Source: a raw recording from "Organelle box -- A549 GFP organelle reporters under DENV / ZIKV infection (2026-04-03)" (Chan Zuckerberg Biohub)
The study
Live A549 human lung adenocarcinoma cells, each well carrying one GFP-tagged organelle marker, were imaged in 3D every 6 h on a spinning-disk confocal under four conditions: two uninfected wells, dengue virus and Zika virus. Filming began a few hours after virus was added to the infected wells; no dose is given.

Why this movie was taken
It is one uninfected control field (well B2) from a systematic collection, not chosen for what it shows, so it may be uneventful. With this marker there are 16 uninfected fields (wells A2, B2), 9 dengue (C2) and 9 Zika (D2); fields of one well may overlap and are not independent replicates. Two grey panels show the same field. Left: GFP-tagged NCLN, a marker for endoplasmic reticulum, as a maximum projection that may not span the cells' whole depth, reduced in size, gamma 0.7, fixed contrast; the brightest parts can saturate. Right: label-free phase reconstructed from brightfield, one plane. No channel reports infection, and the predicted nucleus and membrane channels are not shown. 0.352 µm per pixel. Only 4 frames, at 0, 6, 12 and 18 h after the first; cells can move, divide or detach unseen between them. No correction for bleaching, drift or focus.

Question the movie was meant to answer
Without virus, what do the cells and the distribution and brightness of the NCLN reporter look like over 18 h, as a baseline for the infected wells?

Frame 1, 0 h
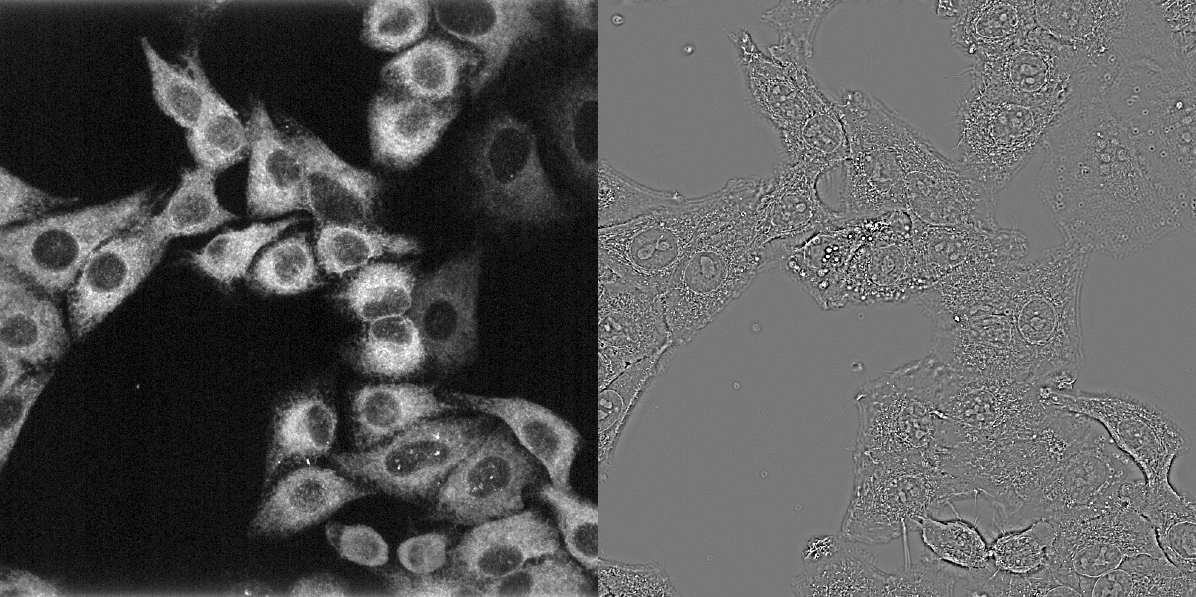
These A549 cells are running a normal secretory system, and GFP-tagged NCLN (nicalin) shows where its membranes lie. Nicalin is an ER membrane protein; in other work it joins TMEM147 and NOMO at the ribosome-bound translocon that helps insert multi-pass membrane proteins. Dengue and Zika make their polyprotein at the ER and remodel its membranes into replication sites, so this uninfected well shows how much the ER varies without virus.

The cells are attached and subconfluent, spread in loose islands with open space to migrate into. Their ER looks ordinary: NCLN is densest around the nucleus, thins toward the cell edges, and in several cells traces the nuclear rim, as expected because the outer nuclear envelope is continuous with the ER. The faint signal over nuclei is probably ER above or below them, merged by projection.

Reporter level already differs between neighbours: compact cells are bright, while some broad, flat cells are dim, through lower expression, thinner ER or both. A few cells carry bright puncta near or over the nucleus, of unknown identity. Two small cells near the bottom, touching at a narrow point in phase, are probably recent daughters. One central cell holds many refractile vesicles, so even this baseline includes unusual cells.

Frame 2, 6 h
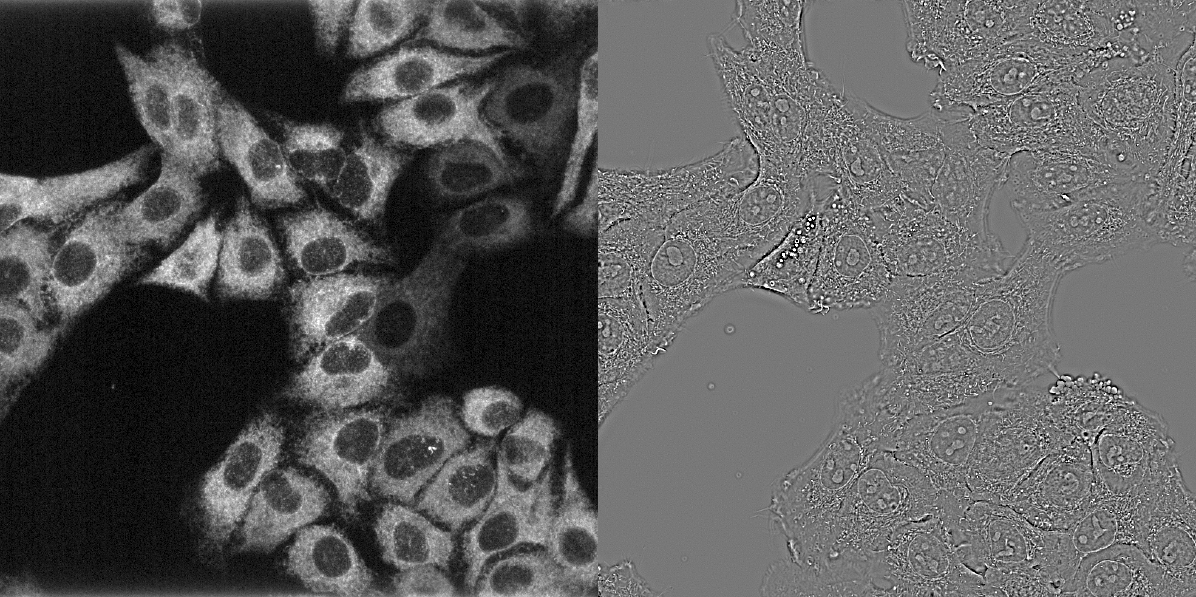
Over these 6 h the cells rearranged by migrating and spreading while their ER kept its basic layout: NCLN is still densest around nuclei and thins toward the edges. The lower island is more closely packed, with more nuclei in view, through migration, division or both; no mitosis was caught. The two small cells there are no longer a distinct rounded pair, probably because they spread.

Reporter differences persist in cells that can be followed. The two bright cells with facing nuclei remain beside the same dim cell, which now stretches toward other dim cells, so its low signal probably reflects stable expression or a thin ER rather than a passing state. Puncta also persist over two neighbouring nuclei, though their pattern has changed.

Many nuclei in the lower island look darker and more sharply outlined, probably because flatter cells have less ER above them, though a focus shift could do the same. The vesicle-filled cell is narrower but still attached and NCLN-bright.

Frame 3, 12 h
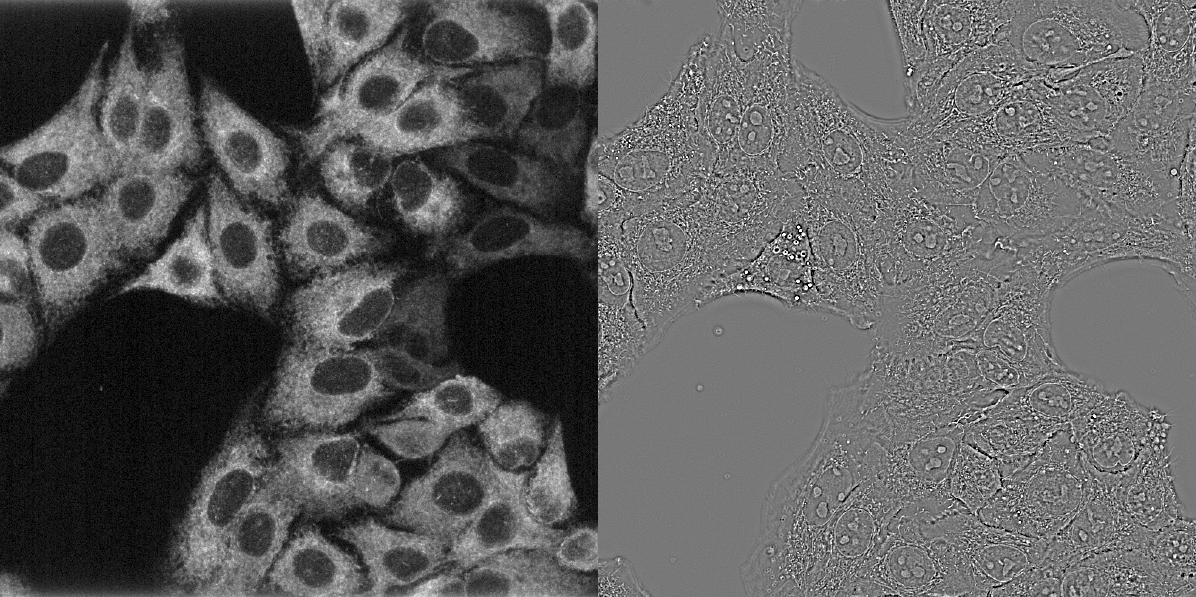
The uninfected cells keep spreading and filling gaps, and as they cover more ground their NCLN signal becomes thinner, while staying dense around nuclei. The mean over clearly labelled cell area is about 9% lower than at 0 h, yet that area has grown from about 36 to 49% of the field and the summed signal has risen. The same ER spread over flatter cells would do this; bleaching or lower expression could contribute. Upper-left neighbours close part of the space between them, and the lower island keeps a thin lamella at its open edge, which has advanced only in places.

One of the two cells with puncta over the nucleus is no longer recognisable in the lower island. Two small, smooth-edged cells with even NCLN and poorly outlined nuclei lie near its place, resembling the rounded pair at 0 h, so it probably divided; the mitosis itself was missed. The other punctate nucleus keeps only a few faint specks, and one of the small cells has a single speck. Division, dispersal or a shift out of the projected depth could each explain the loss, and such clusters can come and go without virus.

Next to the two bright cells, the broad dim cell has given way to two smaller dim profiles; it may have divided, passing on its low reporter level, though its track is uncertain.

The vesicle-filled cell remains attached and NCLN-bright and has spread into a triangle with a clearer nucleus, which argues against it dying.

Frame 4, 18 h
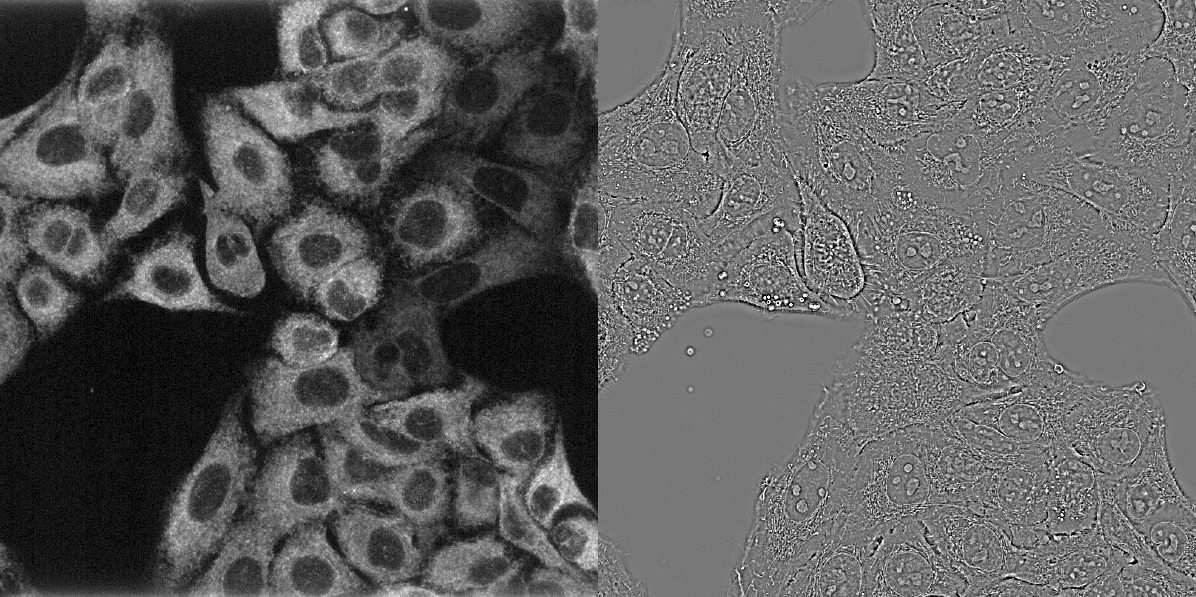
The uninfected cells keep multiplying, and one now appears to be in mitosis. Beside the vesicle-filled cell, what is probably the same broad neighbour has pulled into a smooth teardrop with a thick phase edge and thin fibres left on the ground around it. The oval nucleus of 12 h has been replaced by a smaller, irregular, two-lobed zone without NCLN, set in unusually even ER; phase there shows coarse bars instead of a nuclear outline and nucleoli. This fits condensed chromosomes excluding the ER in a cell that rounded up and left retraction fibres, as adherent cells do at mitotic entry (PMC9106588). Without a DNA label, a folded nucleus in a retracting cell remains possible.

Other divisions were probably missed. The upper of the two bright cells is no longer recognisable, and two small, compact, NCLN-bright cells lie near its place, probably its daughters. In the left group, two small nuclei with an NCLN seam between them lie where one large round nucleus had been. The two dim profiles now appear as paired nuclei within one dim area, so my suggested division is less secure there: this could be a binucleate cell or two touching daughters.

The ER holds its perinuclear layout, but its mean brightness has fallen a further 5% or so, to about 14% below 0 h, with thinning and dilution by division as likely causes and bleaching not excluded. The vesicle-filled cell still holds many vesicles, now mostly at its edges, and its nucleus is clearer, probably because it has flattened.

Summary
NCLN (nicalin) marks the ER, which is continuous with the nuclear envelope; in other work, nicalin joins the translocon that inserts multi-pass membrane proteins (PMC7505659). In these uninfected A549 cells the ER kept one layout for 18 h, dense around nuclei and thinning toward the edges, while the cells around it spread, repacked and multiplied.

At 0 h the cells form loose islands with open space. Over 18 h they cover more of the ground that stays in view (about 64 to 80%), and nuclei counted by eye there rise from about 30 to 43. Proliferation probably drives much of this, though cells also move in. At 12 h two small smooth cells lie where a punctate cell had been, and at 18 h two compact bright cells lie where one bright cell had been, both probably daughters. A neighbour of the vesicle-filled cell becomes a smooth teardrop by 18 h, with an irregular ER-free centre and fibres around it, and is probably in mitosis. The vesicle-filled cell itself stays attached and keeps many vesicles, which shift toward its edges.

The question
The movie answers this largely for one field. Without virus, the cells stay attached, migrate and divide, and NCLN remains perinuclear in all four frames, with no field-wide collapse or large new aggregate. Brightness differs strongly between neighbours, and dim cells are present throughout.

Brightness is not constant: the mean over clearly labelled cell area falls at every step, by about 14% in 18 h, while labelled area grows and the summed signal rises. One other uninfected field from this well and one from the second uninfected well fall similarly (about 13 and 17%), as does one dengue field (13%), with a smaller fall in one Zika field (8%). A fall of this size therefore should not be read as infection. Thinner ER in spreading cells and dilution by division could explain it; bleaching, gamma and projection may contribute. Nuclei also look more sharply outlined from 6 h, probably through flattening, although focus could contribute.

A few fields still cannot define the baseline. Puncta (0 and 6 h), lobed or paired nuclei, and smooth rounded cells should not by themselves be read as infection. By contrast, the Zika field compared here has cells at 18 h with ER gathered into compact bright masses beside the nucleus, not seen in this field. Flaviviruses concentrate ER there in other work (PMC10754076), but no channel reports infection.

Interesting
1. A neighbouring group of cells stays dim in every frame. Low NCLN reporter may be inherited within related cells, or these cells may simply be flatter with thinner ER. Persistence is fairly secure; inheritance is a guess. Frequent imaging with lineage tracking, 3D integrated signal and a second ER marker would separate these.

2. Bright puncta lie over two lower-island nuclei at 0 and 6 h, but only faint specks remain at 12 h, when one of the cells has probably divided. They could be ER whorls, reporter in lysosomes, or ER in nuclear-envelope folds. Their presence is clear, their identity unknown and the cause of their loss uncertain. Full z-stacks with lysosome and lamin markers would help.

3. Several cells at 18 h have paired or lobed nuclear profiles with NCLN between the lobes, including a dim cell and a left-hand cell that had one large nucleus at 12 h. Recent daughters, envelope folds or failed cytokinesis could each give this, while the teardrop's lobed gap is more likely a chromosome mass. The shapes are clear, the causes are not. DNA, lamin and membrane labels, filmed every few minutes, would distinguish them.

